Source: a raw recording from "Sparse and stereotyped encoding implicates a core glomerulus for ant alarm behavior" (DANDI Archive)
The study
The authors image odour-evoked calcium signals in the antennal lobe, the brain's first smell centre, of living clonal raider ants (Ooceraea biroi). They ask how alarm pheromones are represented across its glomeruli and how alike this is between individuals. The collection covers alarm pheromones, general odorants and a paraffin oil control.

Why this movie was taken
It is one trial of many, not chosen for what it shows, from the unilateral alarm pheromone set. A worker 92-99 days into adulthood receives 12% 4-methyl-3-heptanol from 2.3 to 7.3 s. Olfactory sensory neurons express GCaMP6s (brighter when calcium rises); their axons end in the glomeruli. Right antennal lobe; up is lateral, right anterior, though the picture may be rotated or mirrored. Left: fluorescence, dim planes brightened. Right: rise over the first two volumes, black 0% or less, white +150%; falls are not shown. Two-photon maximum projection of 8 of 33 planes, 35-140 µm deep, so depths overlap. 40 volumes, about 1.2 s apart, 0-47.18 s; 0.385 µm per pixel. Sideways movement was corrected, but not depth drift or bleaching; movement can cause speckle, patches or bright edges at right.

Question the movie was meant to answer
Does fluorescence in the antennal lobe change around the odour pulse, and if so where, when and for how long?

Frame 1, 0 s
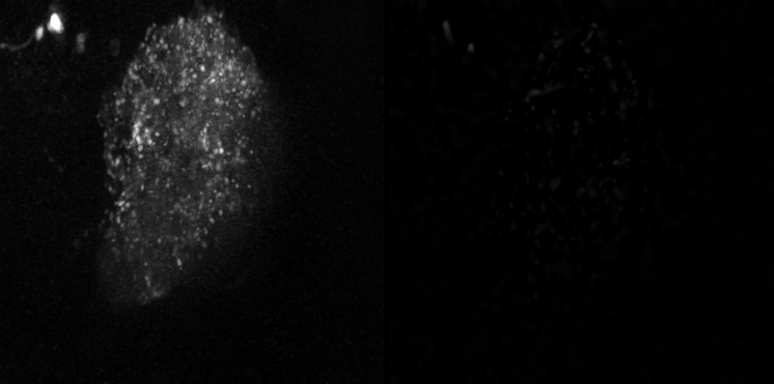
The ant's antennal lobe is waiting at rest, before any pheromone reaches the antenna. Olfactory sensory neurons send their axons from the antenna into this lobe and sort by receptor type, so that axons carrying the same receptor generally end in the same glomerulus. From other work, clonal raider ants have roughly 500 glomeruli. When an odorant opens the receptor channels, the neurons fire, calcium enters their axon terminals, and GCaMP6s brightens there. The signal therefore reports input to the lobe, not the output of projection neurons. The experiment asks which glomeruli 4-methyl-3-heptanol, an alarm pheromone, recruits, and for how long.

At 0 s the axons and terminals fill an elongated, densely speckled lobe; the puncta are probably axon bundles and swellings with much indicator or some resting calcium, so their brightness alone does not mean activity. Single glomeruli cannot be outlined, partly because depths overlap. Beside the lobe, a few very bright bodies, one apparently with a thin process, may be labelled cells or neurites; their identity is uncertain.

No glomerulus-sized area has risen. The faint flecks along edges and puncta fit slight movement, and this volume is itself half of the baseline, so little rise is expected.

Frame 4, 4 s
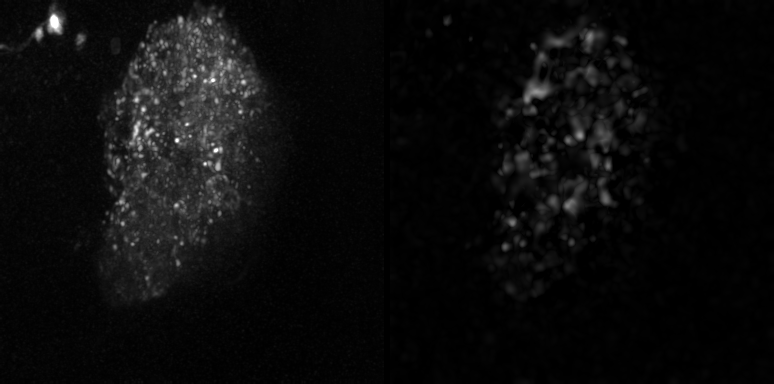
The olfactory sensory axons may be starting to respond, but the tissue is also moving, and this interval does not separate the two. Rises are almost absent at 1 s, faint at 2 s, around valve opening, and by 4 s, within the pulse, form many patches along most of the lobe, the strongest along one margin. That timing could fit pheromone opening receptor channels and calcium entering the terminals.

Three details argue for caution. One broad patch, across the lobe from that margin, was already rising at 1 s, before odour, so spontaneous activity or drift must explain its start. The lobe as a whole brightens by only about 2%: some puncta dim while others appear, as expected if it slides in depth and different axon swellings enter the imaged planes. And the rises are scattered, interrupted by dark gaps, rather than filling a few rounded glomeruli. In another ant of this dataset, given a related alcohol, clear responses first appeared about 4 s after valve opening and stayed within a few rounded glomeruli.

Widespread recruitment is therefore unproven. A real response should grow smoothly in one place and then decay slowly; a displaced lobe should flicker.

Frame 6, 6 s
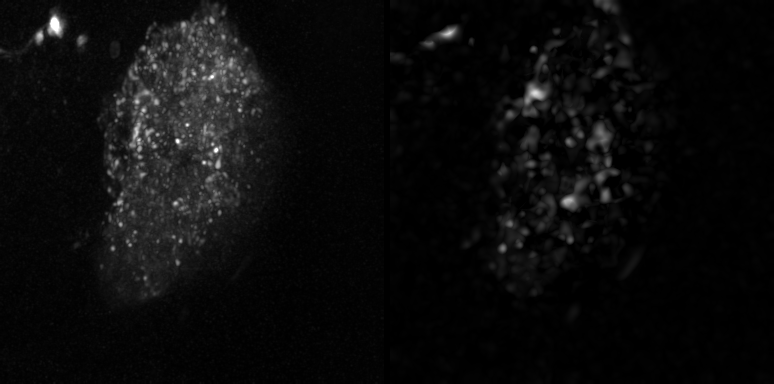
The olfactory sensory axons show no new lobe-wide rise in calcium, although the pheromone is still flowing. Instead the pattern narrows: many of the weaker patches seen at 4 s fade by 6 s, especially toward the upper end of the lobe, while a few persist. The patch on the lobe margin stays in place and becomes more compact and brighter, a broader one across the lobe holds steady, and a central one dips at 5 s, then returns stronger.

Sustained receptor drive to a few glomeruli could produce this, with input to others adapting, but movement is now better supported. By 6 s a rise lines the bright bodies and process outside the lobe, and a streak appears beyond the opposite margin, where no glomerulus is expected. Thin arcs inside the lobe also suggest shifted borders. The marginal patch is the best candidate for real sensory input, though still unproven; its behaviour after 7.3 s should help decide.

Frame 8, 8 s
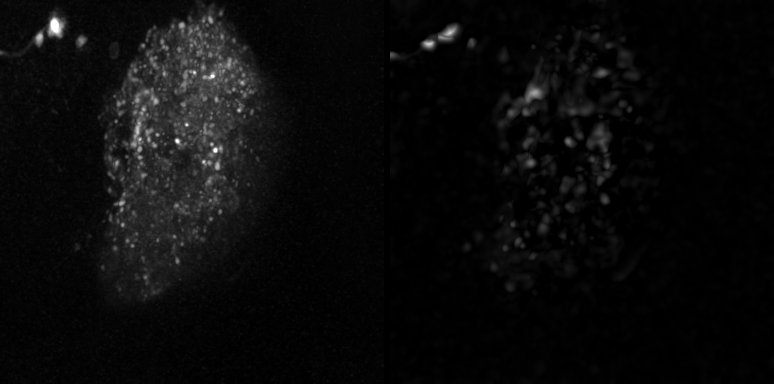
The lobe's strongest rises weaken as the pheromone pulse ends, which could reflect sensory neurons losing receptor drive. The marginal patch peaks at 6-7 s, around valve closure, and is clearly dimmer but still present by 8 s. GCaMP6s falls slowly, so a partial drop is plausible for sensory input to one glomerulus or a few neighbours, but the timing is early: in another ant of this dataset, clear responses to a related alcohol kept growing for about 3 s after closure. The broad patch across the lobe also dims, only modestly.

Other changes do not follow the odour. The central patch is already fading at 7 s and has broken up by 8 s, while a faint diffuse rise appears in the upper lobe. Outside the lobe, the bright bodies and their process rise further as the lobe dims. Their separate, edge-like outlines suggest displacement, although calcium changes in those cells cannot be excluded. The marginal patch remains a possible response site, but one step down after closure is not proof, and a moving lobe could mimic it.

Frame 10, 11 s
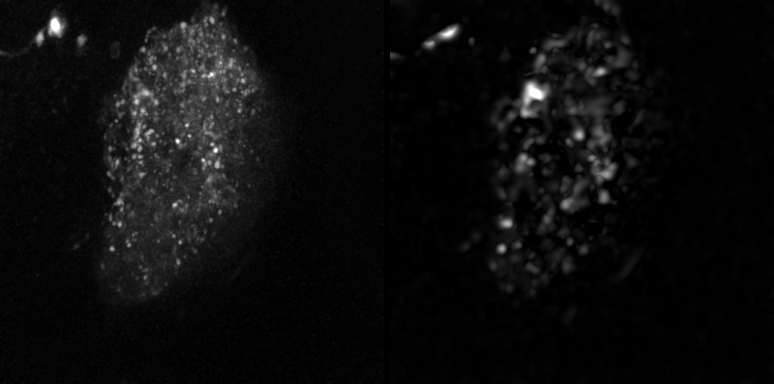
The olfactory sensory axons now show a change that looks local rather than lobe-wide. At 10 s, with most of the lobe quiet and the marginal patch dim, a curved cluster of rises appears across the lobe, about 7 s after the valve opened and just over 2 s after it closed. A second trial of the same odour in this ant shows a matching crescent at the same site and time, so delayed sensory input to one glomerulus is a serious possibility. Slow odour delivery or a response as odour clears could account for the delay.

By 11 s, almost 4 s after valve closure, the marginal patch jumps above its earlier peak, and scattered patches return down most of the lobe. A burst of sensory input could do this, and GCaMP6s could report it within one volume. But many separated patches changing together, with different puncta standing out and the whole lobe only about 3% brighter, fit a fresh depth shift better. The diffuse rise in the upper lobe also ends at 10 s along a straight edge, more like movement during scanning than a glomerular border. The marginal patch's source remains unresolved.

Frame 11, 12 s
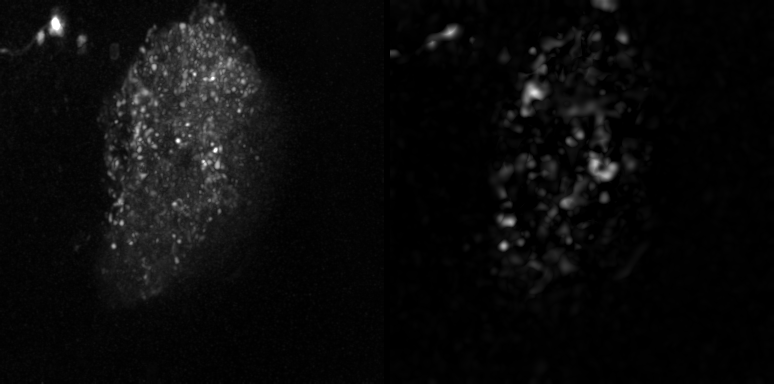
The olfactory sensory axons move back toward rest in most of the lobe, but one site keeps gaining calcium signal. The curved cluster across the lobe brightens and closes into a horseshoe about 10 µm wide around a dark centre, while its surroundings dim. It could be the rim of one glomerulus, where sensory terminals often concentrate in insects. Growth after valve closure does not rule out the odour: in another ant of this dataset, clear glomerular responses to a related alcohol peaked about 3-4 s after closure. The horseshoe also grows at this time in this ant's second trial of the same odour, but not in a trial with 6-methyl-5-hepten-2-one. A bright swelling shifting in depth could form a crescent too, but would be less likely to repeat at the same time.

Elsewhere, the marginal patch has dropped well below its 11 s jump while keeping its shape and place, and many scattered rises in the upper lobe have faded. GCaMP6s could lose part of a brief calcium rise in one volume, but the bright bodies outside the lobe drop at the same time, so a tissue shift explains that shared change better.

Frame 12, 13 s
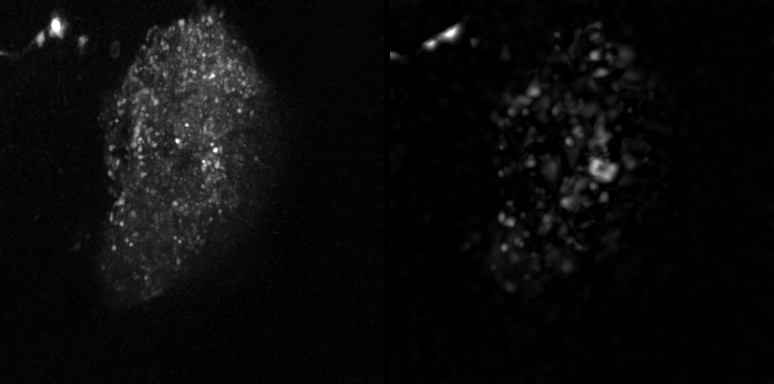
The olfactory sensory axons show no common decay about 6 s after the pheromone valve closed, because one site is still rising. The horseshoe across the lobe strengthens to an average rise of about 50% and nearly closes into a ring, while its surroundings change. This smooth growth over four volumes, from 10 s, fits calcium building in the terminals of one glomerulus better than a flicker of position. Prolonged sensory input is now its likelier cause, although a shifted bright swelling is not excluded.

The rest behaves differently. The marginal patch loses more of its rise and shrinks to a small spot with fainter neighbours. That could be calcium clearing from terminals, but a few puncta in the upper lobe rise over the same volume, and a weak diffuse rise appears near the lower end. Glomeruli sharing one odour pulse should not simply trade places like this, whereas a tilting or sliding lobe would bring different axon swellings into the imaged planes.

The bright bodies and process outside the lobe rebound strongly, so the 12 s shift was not a lasting return to the earlier depth; the tissue is probably still shifting back and forth.

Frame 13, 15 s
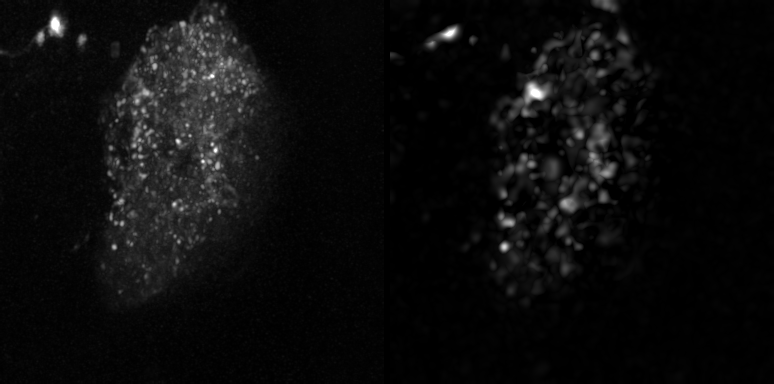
The olfactory sensory axons show another lobe-wide flare of scattered rises, nearly 8 s after the pheromone valve closed. The marginal patch, almost gone at 13 s, returns to a very strong rise in the same place. A band of weaker rises appears along the nearby lobe border and a streak appears at the lobe's top edge, outlining the tissue rather than filling glomeruli. This repeats the 11 s pattern. A second burst of sensory input is possible, but the lobe sliding again in depth is likelier, so movement probably drives much of the marginal patch's swing.

The horseshoe dims by about a third and breaks into separate beads in the same volume. Tissue moving partly out of the imaged planes would do this to an active glomerulus too, so its break-up does not count against sensory input; some calcium decay could contribute. The bright bodies outside the lobe also dim slightly. A faint, smooth oval in the central lobe stays put and brightens slightly; its shape is more glomerulus-like, but its rise is too small to assign to the odour.

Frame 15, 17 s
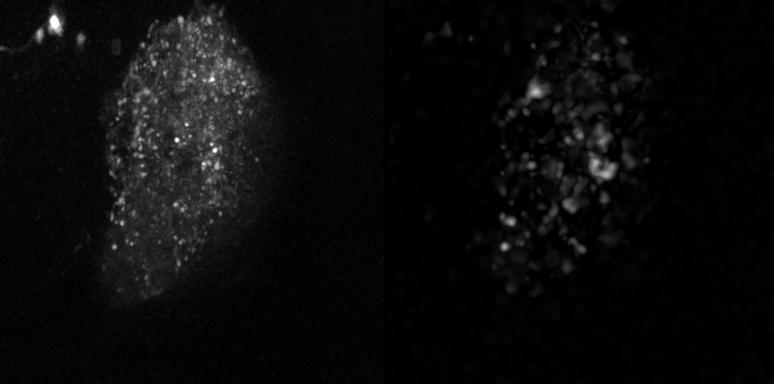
The olfactory sensory axons swing back to a pattern much like that of 12 s, although the pheromone valve closed nearly 10 s ago. The marginal patch stays strong at 16 s and then drops by 17 s, and many weaker rises along the lobe border and upper lobe fade. The bright bodies outside the lobe lose their rise almost completely, more than in their partial dip at 12 s. The simplest reading is that the tissue has returned to a similar depth. Streaks beyond the opposite margin at 16 s, where no glomeruli are expected, also point to movement.

As this shift passes, the horseshoe re-forms as a compact crescent at close to its 13 s strength. Its return to the same shape and place shows a reproducible structure, and its rise across changing tissue positions fits calcium that is still raised in one glomerulus, with movement modulating how much is imaged. Local inhibition of sensory terminals could in principle make two glomeruli alternate, but would not readily explain the bodies and streaks. The central oval turns rim-like and fades, weakening its case as a glomerulus responding to odour.

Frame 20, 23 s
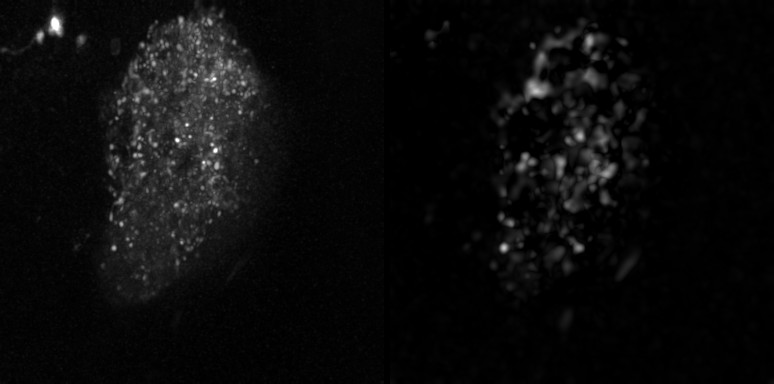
The olfactory sensory axons of the horseshoe hold a strong rise 11-16 s after the pheromone valve closed, slipping only gradually from 18 to 23 s even while the rest of the lobe flares and fades. It stays a compact crescent through 21 s, including when the marginal patch flares, and breaks partly into beads by 23 s. A slow decline like this fits prolonged calcium in one glomerulus. In another ant given a related alcohol, clear responses took more than 10 s to halve.

Elsewhere rises come and go without decaying. The marginal patch flares at 18 s, roughly halves by 19 s, partly recovers and strengthens again at 23 s. At both high points an arc lights up along the upper lobe border, tracing the tissue edge rather than a rounded glomerulus. At 23 s a streak also appears in the fluorescence beyond the opposite margin, so structures outside the lobe are entering the imaged planes. Muscle, gut or haemolymph pulsation probably moves the brain, though sampling every 1.2 s could disguise its rhythm.

The alternation considered earlier does not hold, and a single back-and-forth depth shift is too simple; different planes probably move differently. Several smaller mid-lobe spots persist, fitting a lasting offset from baseline.

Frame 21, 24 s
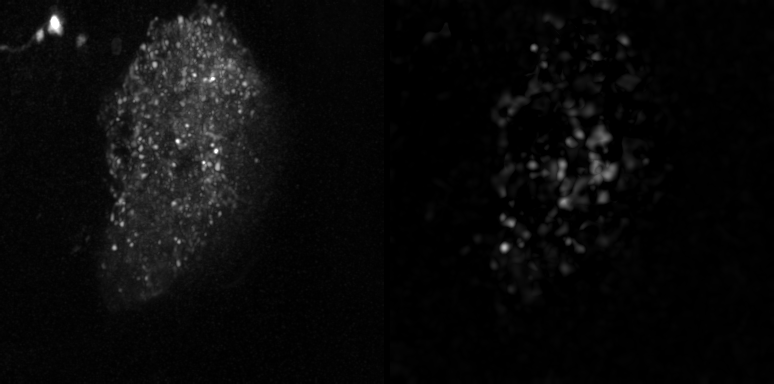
The olfactory sensory axons lose most of the upper-lobe flare within a single volume, nearly 17 s after the pheromone valve closed. The marginal patch falls from strong to barely visible, and the arc along the upper border vanishes with it. GCaMP6s usually releases calcium too slowly for so complete a loss in about 1.2 s. The streaks beyond the opposite margin disappear in the same step, so the tissue slipping back toward its earlier depth explains the change better than terminals falling silent together.

The middle of the lobe behaves differently. The horseshoe keeps its rise, about 35% on average, and regains a compact crescent from its 23 s beads, so it is not part of the flare that collapsed. Calcium still raised in one glomerulus explains that better than the movement seen here, which changes its outline more than its strength. A neighbouring broad patch and several small spots also hold their places; the broad patch began rising before the odour, so lasting offset or ongoing activity is likelier there.

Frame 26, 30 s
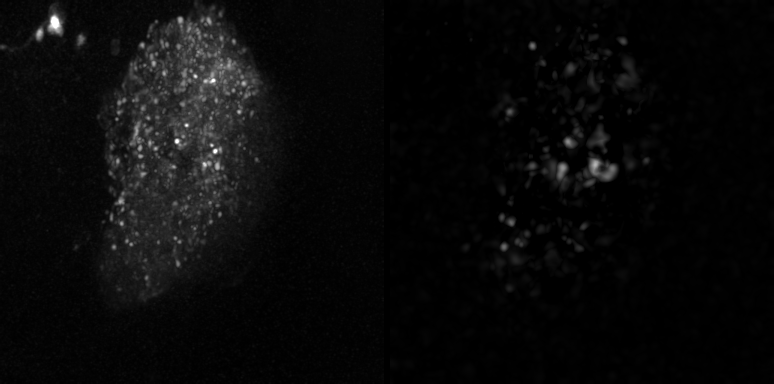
The olfactory sensory axons keep a small set of mid-lobe rises while most of the others come and go, 17-23 s after the pheromone valve closed. Weak rises thin out sharply at 25 s, return across much of the lobe at 27 s, then fade again by 30 s. The marginal patch does not flare again.

A streak at the lobe's top edge is present at 24, 27 and 29 s but absent at 25, 28 and 30 s. From 27 s the horseshoe follows the same beat, slightly weaker and more beaded when the streak is present and more compact when it is absent. Sensory terminals are unlikely to change in step with the tissue edge, so this supports pulsation of the brain, probably sampled too slowly to reveal its true rhythm; alternation in the scan could add to it.

That beat is a modest ripple on the horseshoe's rise, which persists at roughly 60% of its 13 s peak. Calcium slowly clearing from one glomerulus fits best there. For the patch above it and an elongated spot nearby, a lasting depth offset remains at least as likely.

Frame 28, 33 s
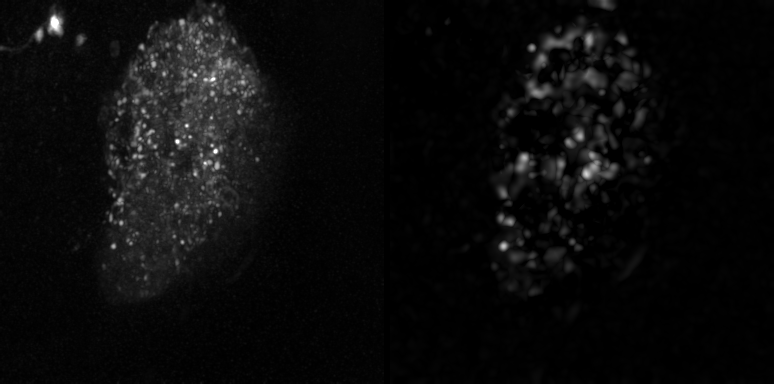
The olfactory sensory axons show another broad flare of rises about 25 s after the pheromone valve closed, too late to be simple decay of the odour response. It builds over two volumes: by 31 s a thin line traces part of the upper lobe border, and by 33 s patches crowd the upper lobe and its margins. The lobe as a whole brightens by only about 2%. Streaks also appear at its top edge and beyond the opposite margin, so depth movement again explains this better than a late burst of sensory input.

The horseshoe stays compact at 31 s, gains a bright neighbour, then breaks into beads as the top-edge streak returns at 33 s. That supports their earlier link, but the streak was absent for two volumes running, at 30 and 31 s. Strict every-other-volume alternation therefore fails, weakening a scan cause in favour of irregular or undersampled pulsation. A central pair of spots persists, but its cause remains unresolved.

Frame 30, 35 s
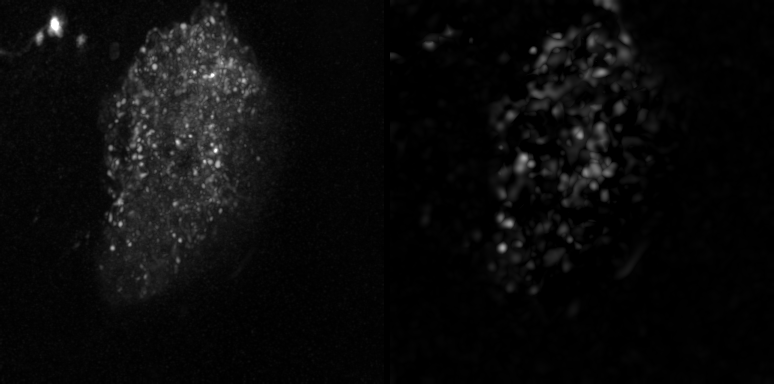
The olfactory sensory axons lose part of the 33 s flare without settling to rest, about 28 s after the pheromone valve closed. Many rises weaken at 34 s, but fresh weak ones crowd the upper and middle lobe by 35 s, so this is not the common decay expected as calcium clears from terminals.

The top-edge streak and the one beyond the opposite margin both fade at 34 s and return at 35 s. A small elongated patch on the other side of the mid-lobe dips and recovers with them, while the horseshoe region is more clumped at 34 s and breaks into dimmer beads at 35 s. This repeats the earlier link between the horseshoe and tissue position. The bright bodies outside the lobe regain a faint rise at 34 s and keep it, so they probably follow a slower shift on top of the pulsation.

In the central pair, one spot nearly disappears as a bright axon swelling there dims; calcium loss or that swelling leaving the imaged planes could explain it.

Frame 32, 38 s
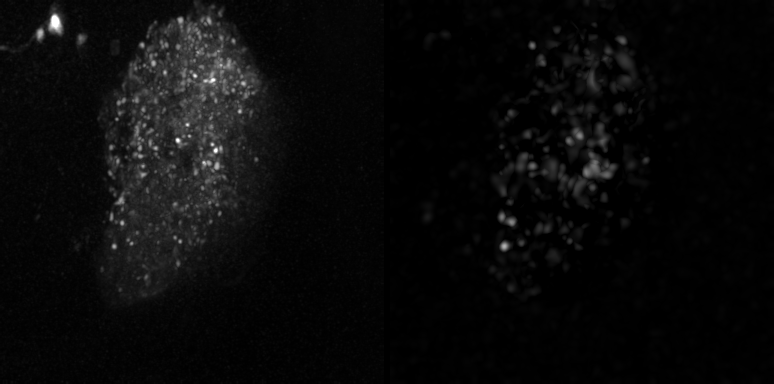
The olfactory sensory axons hold their widespread rises at 36 s, then lose most of those in the upper lobe by 38 s, about 30 s after the pheromone valve closed. The streak beyond the opposite margin and the edge-like rise around the outside bodies fade in the same step. Tissue returning toward an earlier depth explains this better than calcium clearing from many terminals together. The outside bodies also drop here, so the slower, separate shift suggested at 35 s is less secure.

As the streaks disappear, the horseshoe region condenses again into a compact clump, repeating its earlier dependence on tissue position, although its average rise is now about half its 13 s peak, as slow calcium decay would give. The missing member of the central pair returns in place with its bright axon swelling, so that swelling probably moved out of the imaged planes and back. The smooth mid-lobe oval first noted at 15 s shows clearly again at 36 s and weakens by 38 s; it could be a glomerulus, but its waxing and waning does not follow the odour. A few lower-border spots persist throughout, fitting a lasting offset.

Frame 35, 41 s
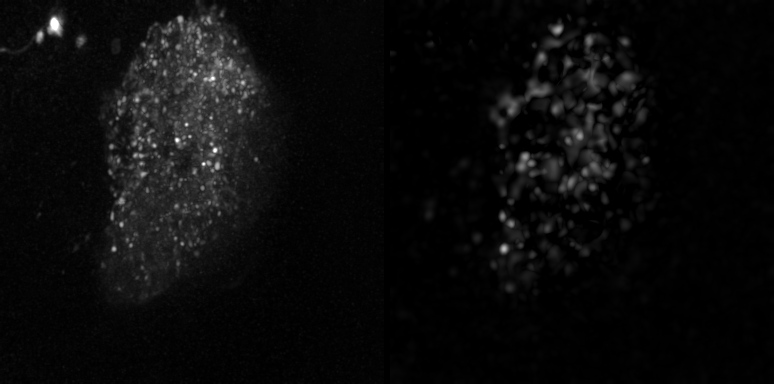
The olfactory sensory axons enter another broad flare 31-34 s after the pheromone valve closed, but this one builds over about three volumes and stays up instead of reversing. Rises spread through the upper lobe at 39 s, and by 40 s a curved band follows the lobe border to a ring around a dark spot, both still present at 41 s. Renewed sensory input could build this way. However, the lobe does not clearly brighten overall, and the rises trace its border and the gaps between puncta, so a slower depth drift remains likelier.

The streak beyond the opposite margin returns faintly at 39-40 s and is gone by 41 s while the flare persists. That streak therefore does not track every flare, suggesting drift on top of pulsation. The horseshoe clump loosens into weaker pieces, whereas the central pair and lower-border spots largely hold, still fitting a lasting offset. The horseshoe's rise is now little more than a third of its 13 s peak, so it alone declines as a slow response would; the flare around it does not.

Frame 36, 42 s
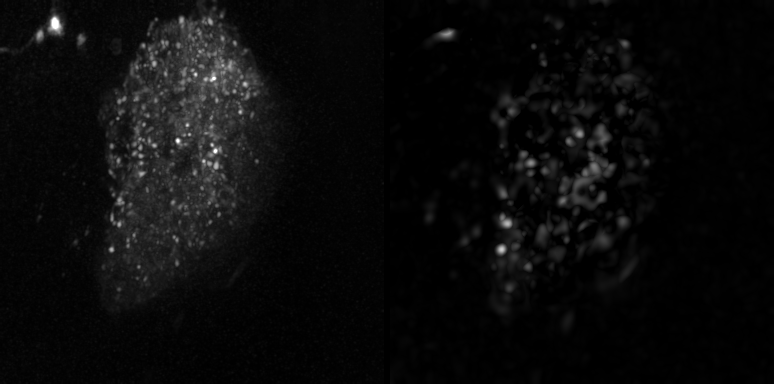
The olfactory sensory axons lose most of the upper-lobe flare in a single volume, about 35 s after the pheromone valve closed, so the 41 s idea of a slow drift that stays up no longer holds. The band along the lobe border and the patches above it fade together, faster than GCaMP6s would normally let so many terminals dim. In the same step the bright bodies outside the lobe regain an edge-like rise, and a faint curved streak appears just outside the lower lobe in the fluorescence too. Tissue shifting in depth explains this better than axons falling silent.

The mid-lobe again moves the other way: a smooth, nearly closed ring stands out roughly 10 µm below the horseshoe, next to it but at a different site. It could be the rim of a neighbouring glomerulus, but its appearance with the shift points to position, not renewed input. The horseshoe itself stays weak. The central pair and lower-border spots persist, still fitting a lasting offset.

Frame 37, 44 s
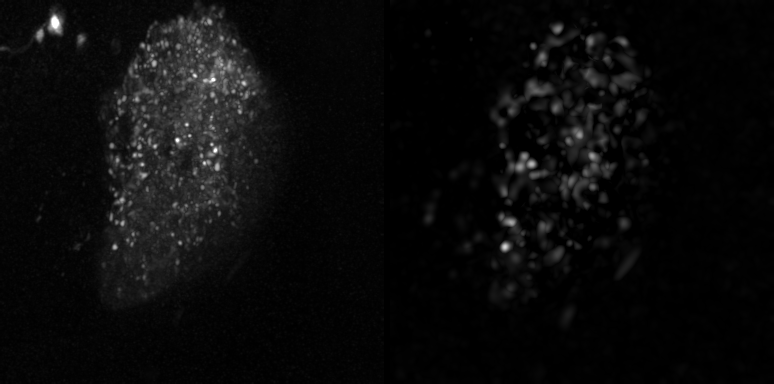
The olfactory sensory axons regain the broad upper-lobe rises within one volume, about 36 s after the pheromone valve closed. The band along the lobe border rebuilds up to the ring around a dark spot, much as at 41 s, so the same structures have come back rather than new glomeruli being recruited. A synchronous burst of input could brighten GCaMP6s this fast, but the lobe shows no matching overall brightening, and the bodies outside it lose their edge-like rise in the same step. Another depth shift is therefore likelier.

The mid-lobe again changes in the opposite sense: the nearly closed ring below the horseshoe opens into a dimmer crescent and the broad patch above the horseshoe breaks up, which weakens that ring as the rim of one active glomerulus. The streak outside the lower lobe remains but straightens, so not everything returns to its 41 s position. The central pair and lower-border spots persist, while a small cluster of spots across the mid-lobe strengthens, probably from axon swellings moving further into the imaged planes.

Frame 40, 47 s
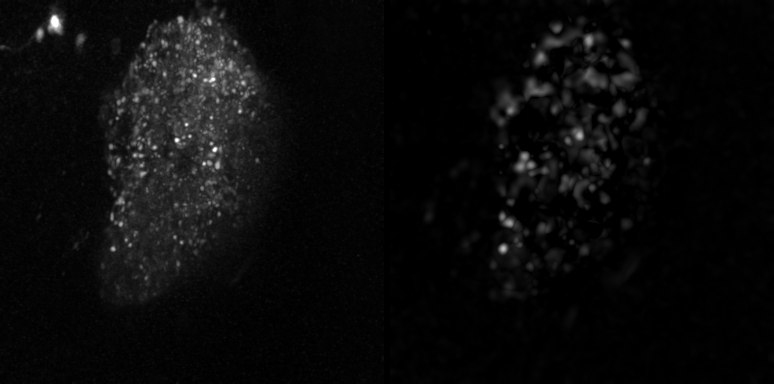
The olfactory sensory axons end the trial with much the same upper-lobe rises they had at 44 s, about 40 s after the pheromone valve closed. The upper-lobe patches, the border band with its ring around a dark spot, the central pair and the lower-border spots hold over four volumes. The tissue has probably settled for now at an offset depth; tonic calcium in these terminals is possible, but the lobe does not brighten overall.

Small shifts continue. At 45 s the mid-lobe cluster dims beside the smooth oval, which fades again by 46 s, when the cluster recovers. The streaks outside the lower lobe fade by 47 s while the lobe's pattern holds, so they probably move separately.

The horseshoe, by contrast, is down to about a quarter of its 13 s peak. Its smooth rise after the pulse and slow fall make it the site most like an odour response, and it repeats in this ant's second trial. The marginal patch peaked near valve closure, but its later flares leave its source mixed or uncertain. Movement could still hide other modest responses.

